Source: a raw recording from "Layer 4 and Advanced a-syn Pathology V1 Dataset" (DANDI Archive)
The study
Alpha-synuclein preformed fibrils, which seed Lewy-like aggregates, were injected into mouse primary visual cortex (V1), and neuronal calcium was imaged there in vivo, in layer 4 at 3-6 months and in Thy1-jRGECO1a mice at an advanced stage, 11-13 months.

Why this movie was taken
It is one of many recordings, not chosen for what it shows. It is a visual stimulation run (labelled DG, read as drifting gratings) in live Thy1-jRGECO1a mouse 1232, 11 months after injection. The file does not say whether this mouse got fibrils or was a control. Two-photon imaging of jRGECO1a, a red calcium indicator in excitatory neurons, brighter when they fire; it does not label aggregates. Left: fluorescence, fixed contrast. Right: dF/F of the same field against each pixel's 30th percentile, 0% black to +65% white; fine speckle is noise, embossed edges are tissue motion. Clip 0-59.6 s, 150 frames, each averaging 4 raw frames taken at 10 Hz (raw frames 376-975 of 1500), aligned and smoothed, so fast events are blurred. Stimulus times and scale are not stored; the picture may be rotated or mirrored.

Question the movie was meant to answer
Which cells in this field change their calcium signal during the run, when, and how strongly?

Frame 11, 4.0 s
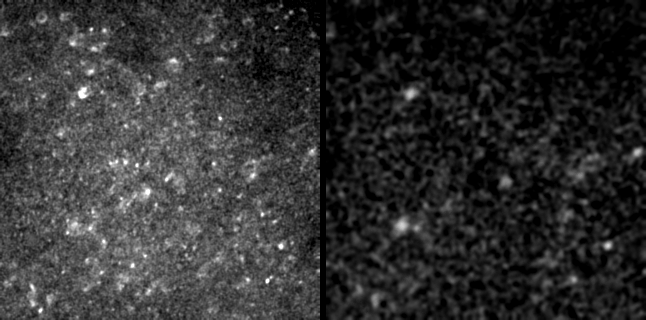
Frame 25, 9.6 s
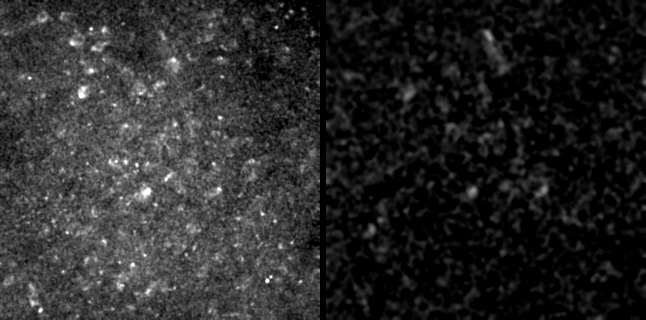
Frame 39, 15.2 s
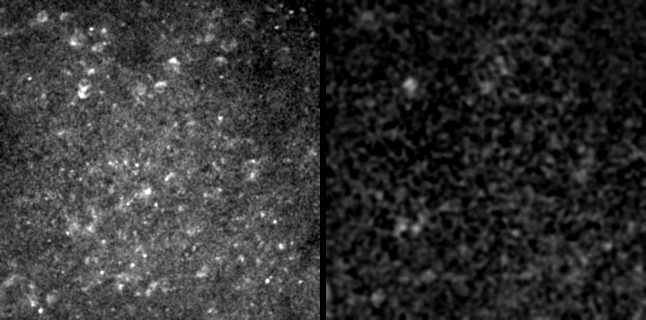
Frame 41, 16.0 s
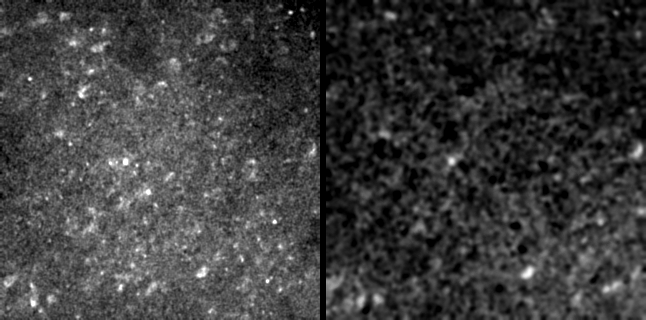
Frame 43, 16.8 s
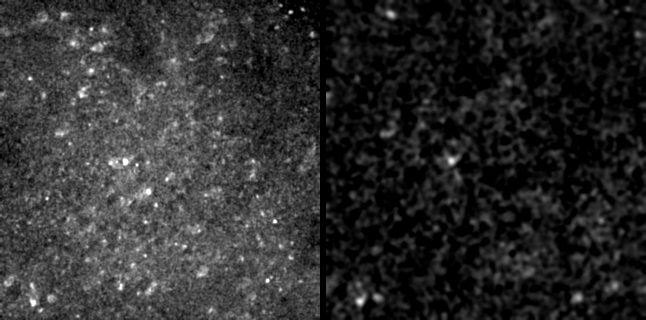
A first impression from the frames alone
The dominant neuron fires mostly in the opposite half of the 4-s cycle from the neuropil. Neuropil highs cluster loosely near multiples of 4 s (about 4, 16, 20, 32, 36, 56 s). Most rises of the compact soma start or peak about 2 s away from these: 2.0-2.4, 6.0-8.0, 10.0-10.8, 14.0, 42.0-43.2, 50.4 and 58.4-58.8 s. Clear exceptions are 4.4 and 32.0 s, when it rises with the field. Its strongest plateaus build while neuropil is easing or low. If the 4-s rhythm is the stimulus cycle, this cell could prefer the other phase (offset, grey period, or a different part of the grating sequence), or be released when local drive and inhibition wane. The notes say neuropil does not explain the plateaus but do not report a preferred phase. The pattern was found after the fact in about nine events.

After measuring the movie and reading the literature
Brightest cell is not opposite the 4-second rhythm
Cells and background in this visual cortex field pulse about every 4 seconds, probably with the visual stimulus, but the brightest neuron follows that beat at most weakly and runs a little over one second ahead of the background rather than opposite it.

First, what could not be tested: stimulus times are not stored, the remaining raw frames are unavailable, and the same neuron was not found in the mouse's other two movies. Any on, off or disinhibition reading is therefore untested.

The reader proposed that the brightest neuron fires opposite to the neuropil in a 4-second cycle. The cycle is real. Neuropil brightness has its strongest period at 4.0 s (fold p=0.0002), and so do 4 of 5 other movies within 0.05 s. Individual cells agree: across six movies, 96 of 261 active sites lock at 4.0 s, against about 6 per control period. Image sharpness falls when neuropil is bright, but removing the contrast of static puncta leaves the neuropil rhythm. A grating cycle is the likely source, by inference. Not every test is strong: in this movie the AR(2) p is 0.07 and the peak-time Rayleigh p is 0.16.

The antiphase is not real in any strict sense. The soma's correlation with neuropil is 0.01, and its 4-s phase is 104-120 degrees away across masks, a lead of about 1.1-1.3 s. The reader compared when the soma begins to rise with when the neuropil peaks. Compared rise with rise, the two are about 1.3 s apart, not 2 s. Activity is 1.35 times higher in the neuropil-low half, but 24% of shifted traces match that. Such offsets are common: 9 of 20 locked sites here lie at 60-120 degrees and only 1 of 20 beyond 120.

Whether the soma is locked at all is unsettled. For it, the neuropil-subtracted fold gives p about 0.05 at 4.0 s and nothing at six control periods; 10 of 14 onsets fall near 2.2 s (shuffle p=0.02, target chosen afterwards); and the first and last thirds agree. Against it, the raw fold p is 0.10, the AR(2) p is 0.17, never-saturated pixels give 0.26, the middle third shows nothing, and the soma's own strongest period is 8.9 s. The fold test also gives 7-13% false positives at 0.05. I put weak, ordinary locking at about 50%, none at 45% and true antiphase at 5%.

In none of the five other movies is the most active cell opposite to the neuropil, though two of those cells are not locked and 1258 lacks a clear neuropil phase. Neuropil that follows gratings more reliably than neighbouring cells is already published (PMC5519560). Nothing here bears on synuclein, since treatment is unknown.

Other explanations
(a) True antiphase (offset cell, grey-period cell, disinhibition), about 5%. For: the hand-picked events and the onset lean to 1.8-1.9 s. Against: phase 104-120 degrees; r=0.01; in the five movies with a neuropil rhythm only 3 of 77 locked ROIs lie beyond 120 degrees (1 of 20 here), while 27 of 77 (9 of 20 here) lie at 60-120 degrees, where this soma falls. Offset and disinhibition are untested without stimulus times.
(b) Focus motion. For: brightness-sharpness r -0.8 to -0.86, puncta contrast 0.83 at neuropil highs, visible blur at 35-37 s; in 1232 12m the puncta contrast is itself 4-s locked. Against: soma-sharpness r 0.25, R2 0.02; neuropil fold persists after regression in the five movies with the rhythm. Combined neuropil and sharpness regression does raise the soma fold p to 0.19, so some contribution is possible.
(c) Neuropil contamination or subtraction: phase barely moves from 0 to 1.0x (104 to 116 degrees), but subtraction moves p across 0.05.
(d) Stimulus light leaking into the detector could add to the neuropil rhythm; not tested because dark areas are floor-clipped. It cannot easily give ROIs different phases after subtraction (inference).

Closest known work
Nearest opened: PMC5519560 (passages read). V1 neuropil responses to moving gratings are stronger and more reliable than neighbouring somatic responses. Same: strong neuropil locking beside a weakly coupled cell. Differs: OGB/GCaMP6s, 0.5-0.6 s gratings with 1.5 s grey, known times, no synuclein. Nothing is left as new beyond another example.
PMC6181368 (passages read): Thy1-jRGECO1a V1 cells respond to drifting gratings; no phase relation to neuropil in the passages read.
PMC4537103 (passages read): grating flashes evoke a late reactivation in awake V1, so delayed responses are known; different stimulus and dye.
PMC8643497 (passages read): raised cortical activity after a-syn seeding, with whisking; not V1 gratings.
PMC7092962 (abstract opening only): two-photon studies find about half of mouse V1 neurons respond to gratings; here 20 of 41 ROIs lock.

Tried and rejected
Rejected: strict antiphase; focus as the sole cause; alignment of the rhythm to recording start (phases 1.85, 3.53, 0.15, 0.99, 0.29 s in the five rhythmic movies); matching the soma in other 1232 movies.
Changed on checking: my first draft gave 70% to no locking. Control periods, surrogates and an onset shuffle showed locking confined to 4.0 s, so weak locking is now about even.
Processing: four-frame averaging and 1-2-1 smoothing blur onset times and make fold p-values optimistic. A rhythm of 4 s over 10 frames per cycle is unlikely to come from averaging, given no comparable effect at control periods. Excerpting leaves 15 cycles, too few to settle the soma. Saturation and the 30th-percentile dF/F floor change its shape. Many variants of the soma test were run, uncorrected.

